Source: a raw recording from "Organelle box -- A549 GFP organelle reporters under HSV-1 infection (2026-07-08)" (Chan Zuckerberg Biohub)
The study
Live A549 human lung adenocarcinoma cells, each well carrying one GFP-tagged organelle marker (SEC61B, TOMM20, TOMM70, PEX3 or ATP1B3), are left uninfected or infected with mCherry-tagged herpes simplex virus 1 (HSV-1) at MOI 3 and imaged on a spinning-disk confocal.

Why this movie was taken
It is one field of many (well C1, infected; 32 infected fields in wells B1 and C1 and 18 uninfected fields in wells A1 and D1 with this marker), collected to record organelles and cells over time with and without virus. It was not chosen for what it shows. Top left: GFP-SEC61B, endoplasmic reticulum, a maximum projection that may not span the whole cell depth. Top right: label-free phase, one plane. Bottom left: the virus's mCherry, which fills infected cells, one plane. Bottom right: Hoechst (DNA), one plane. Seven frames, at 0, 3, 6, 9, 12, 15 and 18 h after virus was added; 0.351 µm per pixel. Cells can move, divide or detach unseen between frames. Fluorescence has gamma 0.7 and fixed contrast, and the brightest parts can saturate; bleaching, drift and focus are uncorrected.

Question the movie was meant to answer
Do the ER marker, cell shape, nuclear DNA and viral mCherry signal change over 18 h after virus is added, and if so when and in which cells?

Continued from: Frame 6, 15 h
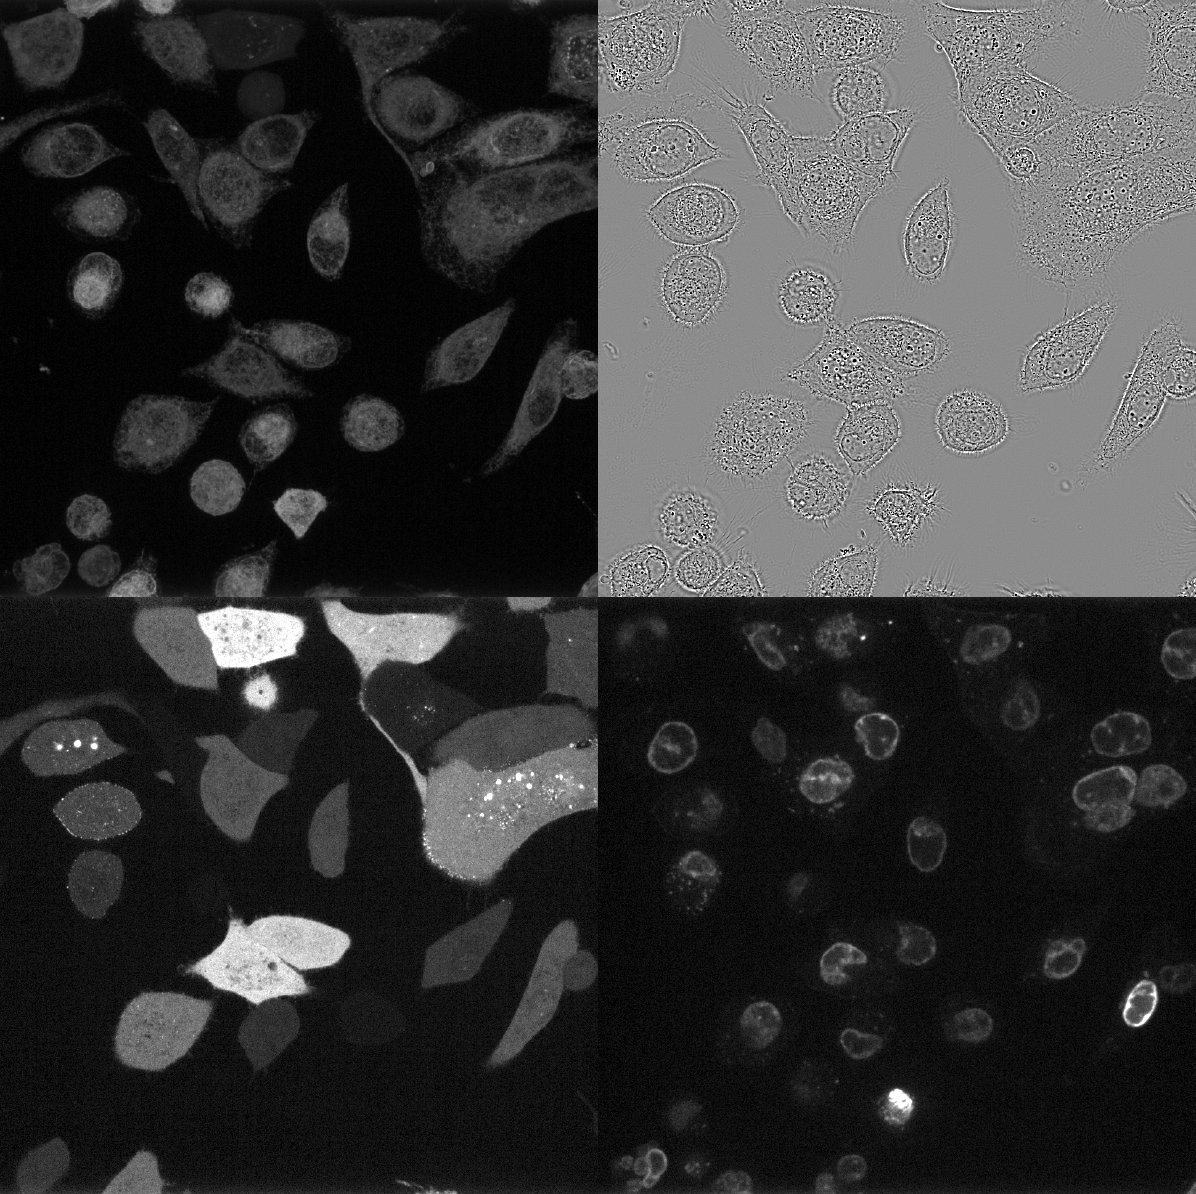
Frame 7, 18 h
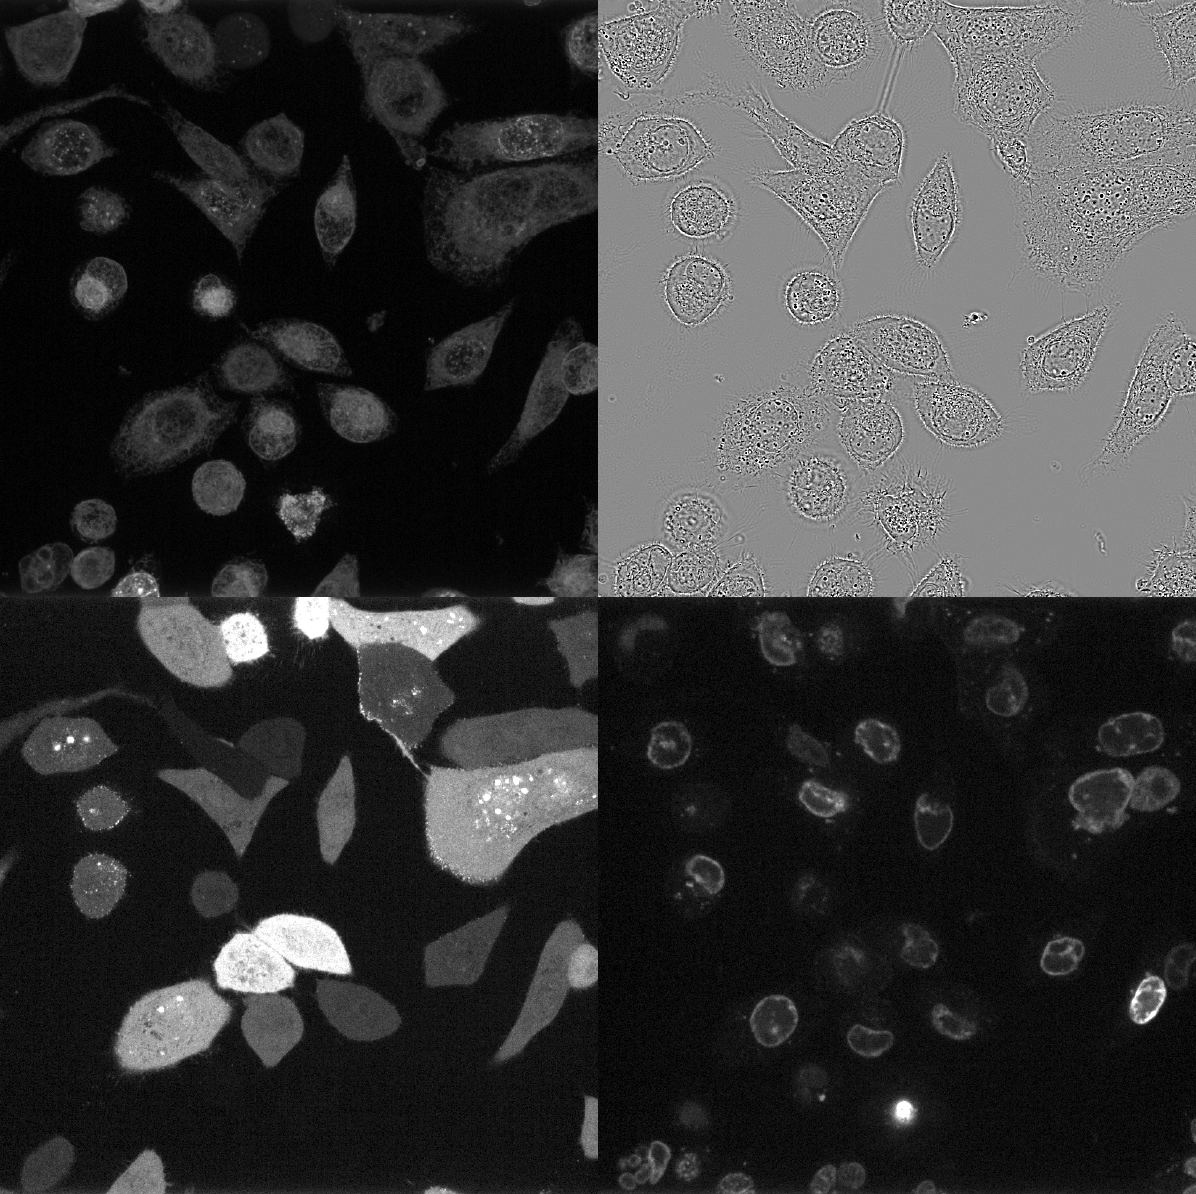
Viral gene expression has now reached nearly every cell in the upper field, including a round cell that was almost negative. Several rounded cells lower down remain negative, so they are uninfected, delayed or blocked before reporter expression. The last cell to round has spread again as mCherry rose, while the central and brightest top-edge cells have contracted, perhaps a late cytopathic effect. mCherry bodies now also appear in the broad cell near the central pair, at the inner face of its nuclear rim, and in a top-edge cell, where most lie outside the nucleus.

Chromatin has moved further to the rim in several nuclei; the broad cell's nucleus now looks larger and paler inside, consistent with expanding replication compartments, with focus contributing.

The SEC61B spots that began at 15 h are now bright in several positive cells and concentrated over rim-stained nuclei, mostly without matching mCherry bodies. Uninfected fields lack this pattern and two other infected fields show it. Because SEC61B reaches the nuclear envelope, folds there during capsid egress would fit, but a projection cannot separate them from ER above the nucleus. SEC61B has also dimmed by about a quarter since 9 h, against 3–6% in uninfected fields. Viral shutoff of host protein production would fit, but mCherry-negative rounded cells dim too and depth may contribute.

The collapsed, mCherry-negative cell keeps its small footprint, with clumped SEC61B and a small, intensely Hoechst-bright nucleus, supporting death.

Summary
HSV-1 delivers its DNA to the host nucleus, and viral proteins then accumulate as the genome is expressed and copied. No cell had detectable mCherry at 0 or 3 h. It appeared in two cells clearly by 6 h, rose steeply in the earliest cells by 9 h, spread through much of the field by 12–15 h, and reached nearly every upper-field cell by 18 h. This stagger may reflect viral dose, entry time and events inside each nucleus; the latest cells could also have been infected by progeny of the first.

Many cells retracted between 3 and 9 h, mostly before detectable mCherry, and several later spread again. From 9 h, and more widely at 12–18 h, Hoechst moved to the nuclear rim, as expected if replication compartments displace chromatin (PMC6832731). mCherry bodies grew in several cells from 12 h, many of the largest inside nuclei. The ER mainly followed cell shape until SEC61B spots appeared over a few nuclei at 15 h and more at 18 h, as overall SEC61B dimmed. One mCherry-negative cell collapsed at 12 h, did not re-spread and probably died.

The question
The movie and its companion fields answer much of it. The viral signal answer is clear: mCherry rises cell by cell from 6 to 18 h. Nuclear DNA redistributes in many positive cells, convincingly at 12–18 h, but shifting focus in one plane prevents reading size or total DNA reliably. Shape changes by 3–6 h: ER-covered area falls from 62 to 35% of the field by 9 h and similarly in two other infected fields, while three uninfected fields fill in, so retraction goes with virus. In single cells it does not track mCherry and is often reversible. SEC61B gains spots over nuclei of some positive cells from 15 h, and its mean level falls about a quarter between 9 and 18 h, against 3–6% in uninfected fields. This is more than bleaching predicts, but projection depth may contribute. The mCherry-negative cells may still be infected.

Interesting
First, SEC61B spots at 15–18 h overlie rim-stained nuclei, here and in two other infected fields but not in uninfected ones. They could be folds of the nuclear envelope, as electron microscopy shows when capsid egress is stalled (PMC6681629, PMC9892522), or ER clusters above it. I am confident of the overlap but unsure of the cause. Full-depth stacks with lamin and capsid labels, or correlative electron microscopy, would test this.

Second, two cells with the dimmest SEC61B end among the brightest for mCherry. At least one was already dim at 0 h, so virus did not cause its low level. Low transgene expression might mark a more permissive state, but with so few cells chance is likely. Correlating starting GFP with mCherry onset across all infected fields would test it.

Third, some weakly mCherry-positive cells have strong chromatin rims, one from 9 h. Reporter output and nuclear remodelling may be partly uncoupled, for example by differing viral protein production. I am moderately sure. ICP8 staining and viral genome counts per cell would test it.

